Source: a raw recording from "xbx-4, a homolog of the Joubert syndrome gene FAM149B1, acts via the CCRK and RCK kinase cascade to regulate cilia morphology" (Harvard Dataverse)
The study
The authors examine XBX-4, the worm homolog of the Joubert syndrome protein FAM149B1, in sensory cilia of live C. elegans, in wild type and in dyf-18 mutants (DYF-18 is the worm CCRK kinase).

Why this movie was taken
It is one recording of many, collected to make kymographs and measure particle velocities in amphid, phasmid and AWA cilia. All recordings were deposited, including those filed as not moving or discarded, so movement should not be assumed. This one shows the tail of a dyf-18 mutant at the phasmid cilia. Grey is XBX-4::GFP, expressed from the xbx-4 promoter (promoter and tag order inferred from the file name); dendrites and tissue autofluorescence may also appear. Single plane, one channel (488 nm), full field 512 x 512 px, 0.133 µm per pixel; 227 frames, 0.301 s apart, 0 to 68.0 s. No stimulus is recorded; age, immobilisation and body orientation are unknown. Light smoothing, fixed contrast with gamma 0.7, no bleach correction; the brightest spots may clip and brightness is not comparable between movies. The stack was probably motion-aligned by the authors, so shifting black borders and whole-image jumps or rotations can be artefacts.

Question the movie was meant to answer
How is XBX-4::GFP distributed in phasmid cilia of a dyf-18 mutant, does any of it move along them, and if so in which direction and how fast?

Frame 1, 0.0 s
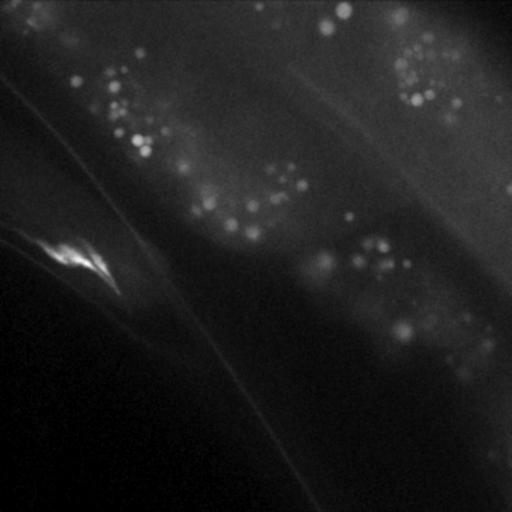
The phasmid neurons PHA and PHB hold XBX-4::GFP in their sensory cilia in this dyf-18 mutant: two closely apposed, brightly labelled strands, broad at one end and drawn to a fine point, as expected for the cilium pair of one phasmid organ. Each neuron normally ends its dendrite in a single cilium, ensheathed by glia and reaching toward an opening in the tail cuticle. A faint process joining the broad end is probably dendrite, making that end the base and the point the distal tip, although no basal marker confirms this.

In wild-type worms, kinesin-II and OSM-3 carry IFT trains outward along axonemal microtubules, and dynein returns them, at roughly 1 µm/s. The kinase DYF-18/CCRK, with DYF-5, helps regulate kinesin distribution and cilium length. The movie therefore tests where XBX-4 resides without normal DYF-18 function, and whether it still travels.

XBX-4 is unevenly distributed now, strongest in the broad proximal part and weaker toward the tip, so loss of DYF-18 does not exclude it from cilia. Overlapping cilia could contribute to the brightest region. The round bodies in the neighbouring tissue are probably autofluorescent intestinal granules. One frame cannot show transport.

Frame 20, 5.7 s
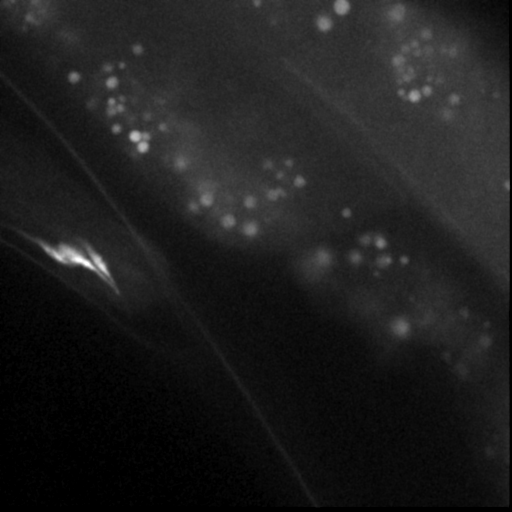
The phasmid neurons keep XBX-4::GFP in the same places over these six seconds: the broad proximal part stays brightest and the tips stay faint, with no gain or loss beyond frame-to-frame flicker. Cargo moving at about 1 µm/s would have covered nearly half the roughly 13 µm labelled length, yet no discrete patch can be followed along either strand. Most of the XBX-4 therefore looks like a steady pool, perhaps bound to the axoneme or membrane. Balanced exchange, or faint trains hidden by that bright pool, would look the same, so transport is not excluded.

The granules hold their arrangement but slide together by about 0.6 µm relative to the cilia, mostly after 3.9 s. This is tissue motion, seen because the stack appears aligned on the cilia, and not vesicle transport. They slide almost exactly parallel to the straight edge between them and the ciliated tail, as two bodies slipping along a shared boundary would, so they may belong to a second worm lying alongside rather than to this animal's own intestine.

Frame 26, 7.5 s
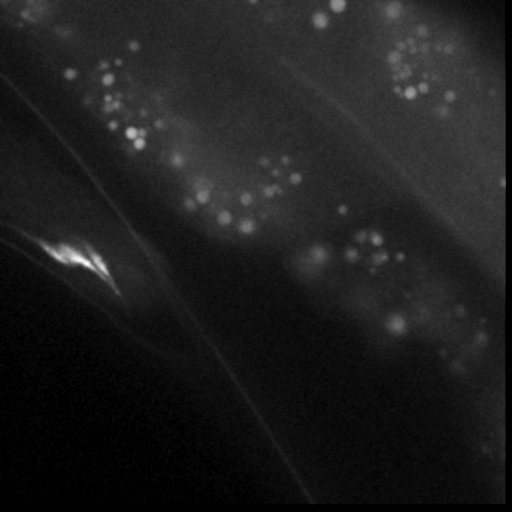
The tail carrying PHA and PHB shifts by about 0.6 µm relative to the neighbouring granule-filled body, roughly along the cilia in the base-to-tip direction, with much of the displacement between 6.0 and 6.6 s. The granules move together with the image border in the aligned stack. So in the original recording they probably stayed nearly still while the ciliated tail moved. A small body-wall muscle movement or passive settling could cause this, and the separate motion supports a second worm.

XBX-4::GFP keeps its bright proximal pool and faint tips, and no discrete patch can be followed along either strand in so short a time. The end of the tip label stays within about 0.1 µm of where it was, so the cilium neither grows nor retracts measurably while the tail is displaced. Tail movement could still blur or imitate faint transport, so IFT-like movement remains neither shown nor excluded.

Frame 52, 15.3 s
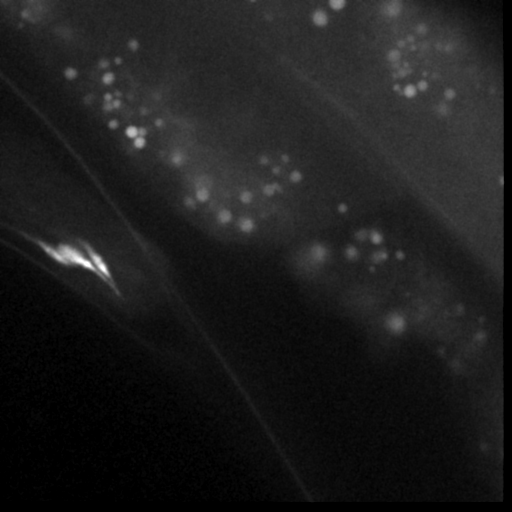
PHA and PHB keep the bulk of their XBX-4::GFP fixed through these eight seconds while a small fraction travels toward the tip. The broad proximal concentration and the bright stretch on the second strand hold their places to within about 0.3 µm, so neither is itself a creeping train. In the thin distal part of the first cilium, however, faint patches move one after another from base to tip at roughly 0.4–0.5 µm/s, and nothing comparable runs back. One can be followed over about 2.5 µm from about 6.5 to 12.5 s.

Movement along the cilium, in one direction and at a fairly steady speed, fits motor-driven IFT and not diffusion. It is slower than the usual 1 µm/s or so. That would fit weakened or mismatched kinesins without DYF-18, but slowing by the mutation is a guess without wild type.

The second strand brightens somewhat and separates better from the first, while the faint tail outline dims, which suggests a small change of focus or tilt rather than new delivery of XBX-4. The ciliated tail also settles about another 0.3 µm against the neighbouring body.

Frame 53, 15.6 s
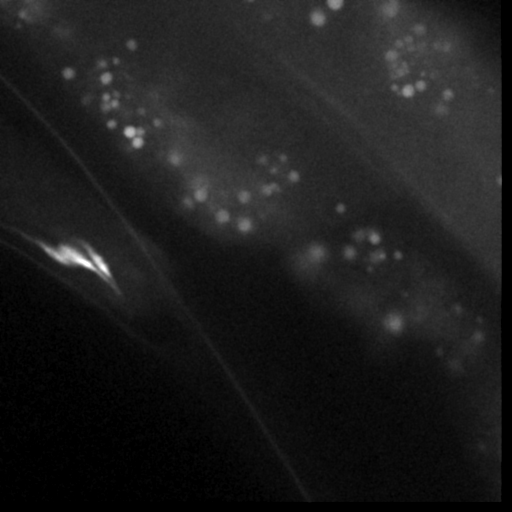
PHA and PHB show no redistribution of XBX-4::GFP in this single 0.3 s step: the bright proximal pool, the separate stretch on the second strand and the faint tips all stay in place. That is uninformative about transport, because cargo at a normal IFT speed of about 1 µm/s would advance only about 0.3 µm, roughly the resolution limit, and would be hard to see against the pool.

The ciliated tail, however, again moves relative to the neighbouring granule-filled body, by about 0.3 µm, oblique to the cilia but broadly base-to-tip. The granules keep their arrangement and shift together with the image border while the aligned cilia hold still, so the granules are not being transported. This one step matches the drift of the preceding eight seconds, so the tail probably moves in small jerks as well as settling. A brief body-wall muscle twitch is a plausible cause, though an alignment correction for passive slippage would look the same.

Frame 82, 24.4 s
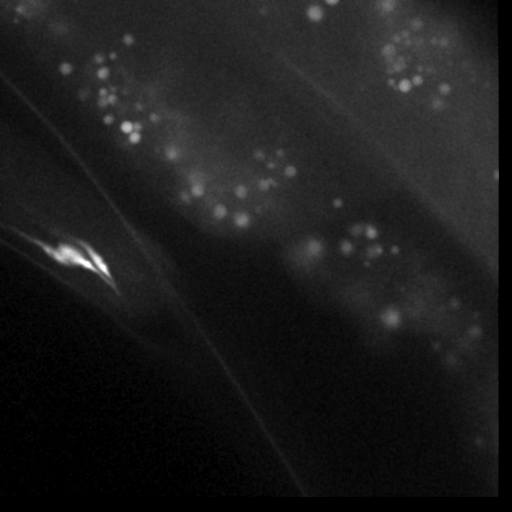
PHA and PHB still hold most of their XBX-4::GFP in the same compartments after nine more seconds, but one small patch now creeps out toward the tip. From about 16 s it lies on the thin stretch of the first cilium just beyond the bright pool, and by about 22 s it has moved about 0.6 µm distally, at roughly 0.1–0.2 µm/s. That is slower than the preceding patches and far slower than normal IFT. The cargo may be pulled by few or slowed motors, or may pause and rebind on the way. Distal exit of small amounts beside an unchanging pool suggests a reservoir that is large compared with its traffic.

The second strand brightens further, and its label now runs back in a faint curve toward the base, so it is probably a whole second cilium. The fine tip dims at the same time. Gain and loss in different places together fit a slow change of focus better than redistribution.

The tail advances another 0.7 µm or so against the neighbouring body, broadly base-to-tip. It moves about half of this by 18.7 s, nearly stops until 22.9 s, then moves roughly 0.4 µm by 24.4 s. This stop-and-go fits weak muscle twitches or stick-slip against the mount.

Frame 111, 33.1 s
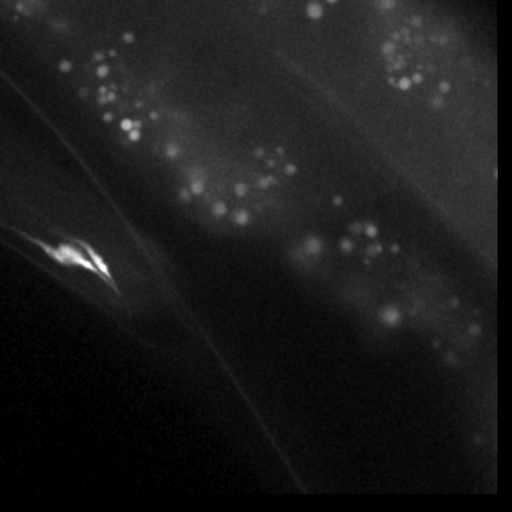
PHA and PHB keep the bulk of their XBX-4::GFP in place, while a faint patch continues slowly toward the tip of the first cilium. Between about 26 and 33 s it advances a little over 1 µm along the thin distal part, at about 0.2 µm/s. It is probably the patch that left the edge of the pool earlier, since it lies in line with that path. The tail is quieter over most of this stretch, so tail slippage does not produce the advance. Slow, persistent movement toward the tip is best explained by anterograde IFT working below its normal speed; no patch is seen returning.

The proximal pool, the bright stretch of the second cilium and the faint tips stay put, so the travelling fraction is small. A retained pool, or balanced exchange, remains the best reading for the rest. Fainter trains could still pass unseen against it.

The tail first moves about 0.45 µm farther against the neighbouring body by about 27.4 s, and then the granules ease back about 0.2 µm by 33.1 s. The image border barely follows this return, so the neighbouring body itself probably creeps a little.

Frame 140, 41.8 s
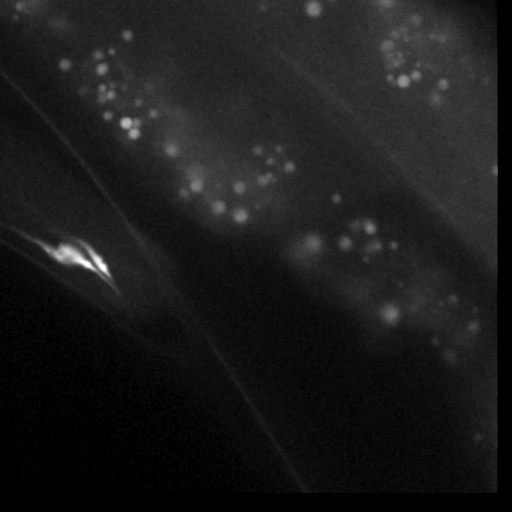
PHA and PHB again keep the bulk of their XBX-4::GFP where it was. The proximal pool, the bright stretch of the second cilium and the faint tips hold their places through another 8.7 s. No patch now stands out clearly enough to follow toward tip or base, so the distal traffic seen earlier is either sparser or too faint to pick out. The pattern has lasted almost 42 s, so delivery of small amounts toward the tip must be nearly balanced by removal, or be too small to matter, because no growing tip accumulation appears.

The ciliated tail moves about 0.3 µm against the granule-filled body, in two small steps at about 35–36 s and 39–42 s. The first moves the image border too, as expected for a slip of the tail; the second does not, so the neighbouring body probably shifts itself. The granules keep their order but shift unequally, about 0.2 µm near the cilia and 0.4 µm or more farther away. This gradient suggests a slight turn of that body as well as sliding. It gives no sign of granule transport.

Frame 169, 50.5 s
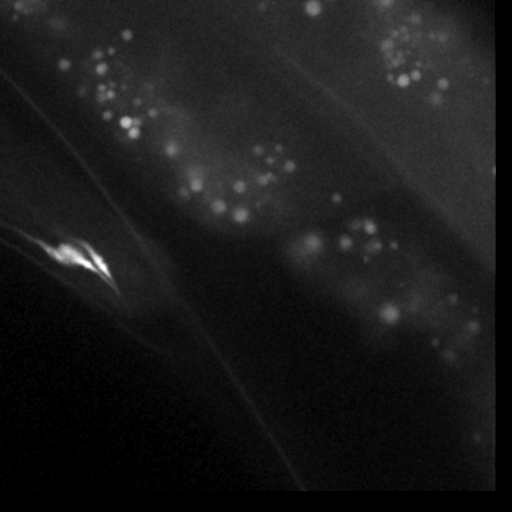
PHA and PHB still keep most of their XBX-4::GFP in the bright proximal pool, the bright stretch of the second cilium and the faint tips. The pattern has now held for about 50 s, several times what cargo at normal IFT speed would need to cross the labelled length. No patch can be followed clearly in either direction during this interval. A large retained pool, with only small and intermittent slow export toward the tip, fits this dyf-18 mutant best so far.

The granule-filled body ends almost where it began relative to the cilia, but only after two opposing movements. It first creeps about 0.2 µm in the base-to-tip direction by about 45 s while the image border stays put, which suggests that this body itself moves a little. Between about 47 and 49 s granules and border then jump together about 0.3 µm the other way, as expected if the tail jerks base-to-tip again. A weak twitch or slippage against the mount would explain the jump; neither movement is granule transport.

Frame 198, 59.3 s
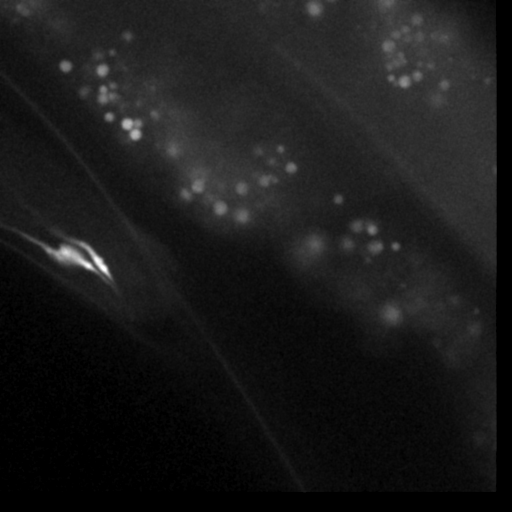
PHA and PHB shift abruptly through the focal plane, showing more of their anatomy without clear redistribution of XBX-4::GFP. In two steps, at about 56.3 and 57.5 s, each completed within a frame or so, the base of the second cilium brightens by nearly half and the faint processes leading away from both cilia by roughly a fifth. The first cilium's pool and the fine tip dim by about 15–20% in the same steps. The second cilium's label now runs back into a faint process that is probably its dendrite.

Movement of XBX-4 toward the base could also brighten basal parts while the tip fades, but cargo at 1 µm/s needs several seconds to cross the cilium, whereas all parts change at once here. Granules in the neighbouring body also sharpen or blur individually. A sudden small change of depth, from a twitch or slip of the tail, is therefore far likelier than retrograde transport or tip shortening.

Late in the interval, granules and image border move together about 0.2 µm base-to-tip, suggesting that the tail recoils slightly. No travelling patch stands clear of these focus steps.

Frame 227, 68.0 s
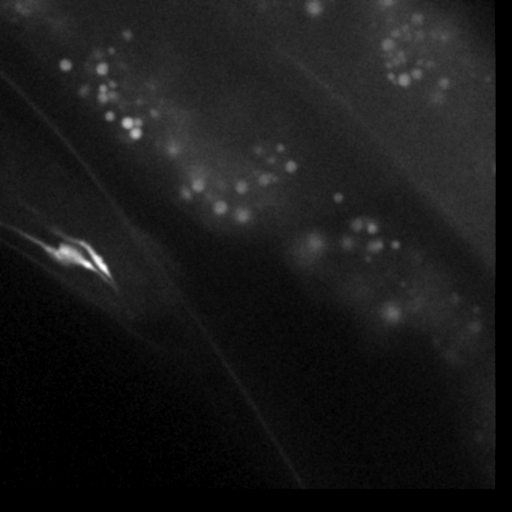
PHA and PHB end the movie with most XBX-4::GFP still held in the same two cilia. The second cilium stays clearly separated from the bright proximal pool, and its faint label still runs on toward the base. The new view has therefore lasted, as expected if the organ settled at a different depth; a brief pulse of retrograde cargo would have passed. The fine tip stays faint but does not visibly retract. No patch can be followed in this last interval, partly because the tip is now dimmer.

The ciliated tail moves only about 0.15–0.2 µm against the granule-filled body, oblique to the cilia. This is small passive slippage or a weak twitch.

Over 68 s, this dyf-18 mutant thus keeps a stable, proximally enriched ciliary pool of XBX-4, probably anchored or in balanced exchange, and exports a small fraction toward the tip. That export was followed in the distal part of the first cilium between about 6 and 34 s, at roughly 0.2–0.45 µm/s, always from base to tip. XBX-4 therefore still travels without DYF-18, probably as IFT cargo, but slowly. Return from the tip was not seen and may be too faint.

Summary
PHA and PHB, the phasmid sensory neurons, carry XBX-4::GFP in two closely apposed cilia. In wild type, kinesin-II starts IFT trains outward and hands over to OSM-3 (PMC11043347), dynein returns them, and DYF-18/CCRK acts through DYF-5 to restrict cilium length (PMC9391949). Without normal DYF-18, XBX-4 still enters cilia: it is concentrated in the broad proximal part and weak toward the fine tip, and this holds to 68 s, so the bulk is probably anchored or in balanced exchange. A small fraction moves. In the thin distal part of the first cilium, faint patches travel base to tip at about 0.45 µm/s between 6 and 15 s, and one creeps on at about 0.2 µm/s between 16 and 34 s. The second cilium brightens gradually from about 12 to 25 s, and abruptly shows its base in two steps at 56.3 and 57.5 s, as the first cilium's pool and the tip dim. Such simultaneous changes fit focus or tilt better than transport. The tail also slips against a neighbouring granule-filled body, probably a second worm, by 2–3 µm in steps, mostly before 28 s. The granules keep their arrangement, so they are not being transported.

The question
The movie answers most of this. XBX-4::GFP enters both phasmid cilia of this dyf-18 mutant, is enriched proximally, weakens toward the tips and continues faintly into probable dendrites. Some of it moves, and the resolved direction is anterograde, at roughly 0.2–0.45 µm/s (about 0.3 µm/s overall), in the distal part of one cilium. No return movement was resolved, and nothing moved at a normal speed near 1 µm/s; regular trains as bright as a tenth of the local signal should have shown there. Weaker trains, and traffic in the second cilium, remain unresolved. Two other dyf-18 recordings of this set gave similar distal speeds, about 0.25–0.35 µm/s. One wild-type recording gave about 0.8 µm/s and another was unclear. Slowing without DYF-18 is therefore likely but not established by so few worms. Proximal enrichment with a weak tip also occurs in wild type, so it is not a mutant effect.

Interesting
First, distal XBX-4 seems slow rather than stationary. Loss of DYF-5, downstream of DYF-18, is reported to disturb kinesin-2 docking and slow the motors (work cited in PMC9391949), so slowed or mismatched motors are a plausible cause. XBX-4 could instead bind trains only part of the time. Confidence in slow outward movement is fairly high, in its cause low. Imaging XBX-4 together with OSM-3, kinesin-II and an IFT-B protein in the same cilium would separate these.

Second, the two cilia look unequal: one has a broad, irregular proximal pool, the other is slender (clearest at 68.0 s). Two wild-type recordings look slender, so the pool could be a swollen segment in the mutant, but overlap, tilt or a PHA–PHB difference could also produce it. Confidence is low to moderate. Z-stacks with a membrane marker and PHA- or PHB-specific labels would test it.

Third, the label spans roughly 13 µm, longer than the 8 µm or so of a phasmid cilium (PMC11043347), and continues into processes leading from both cilia. Label spans at least as long occur in wild type, so this is no evidence for elongation; it more likely includes distal dendrite and staggered cilia. XBX-4 may occupy dendrites as a delivery pool or through overexpression. An endogenous tag with a transition-zone marker, plus FRAP of cilium and dendrite, would test this.

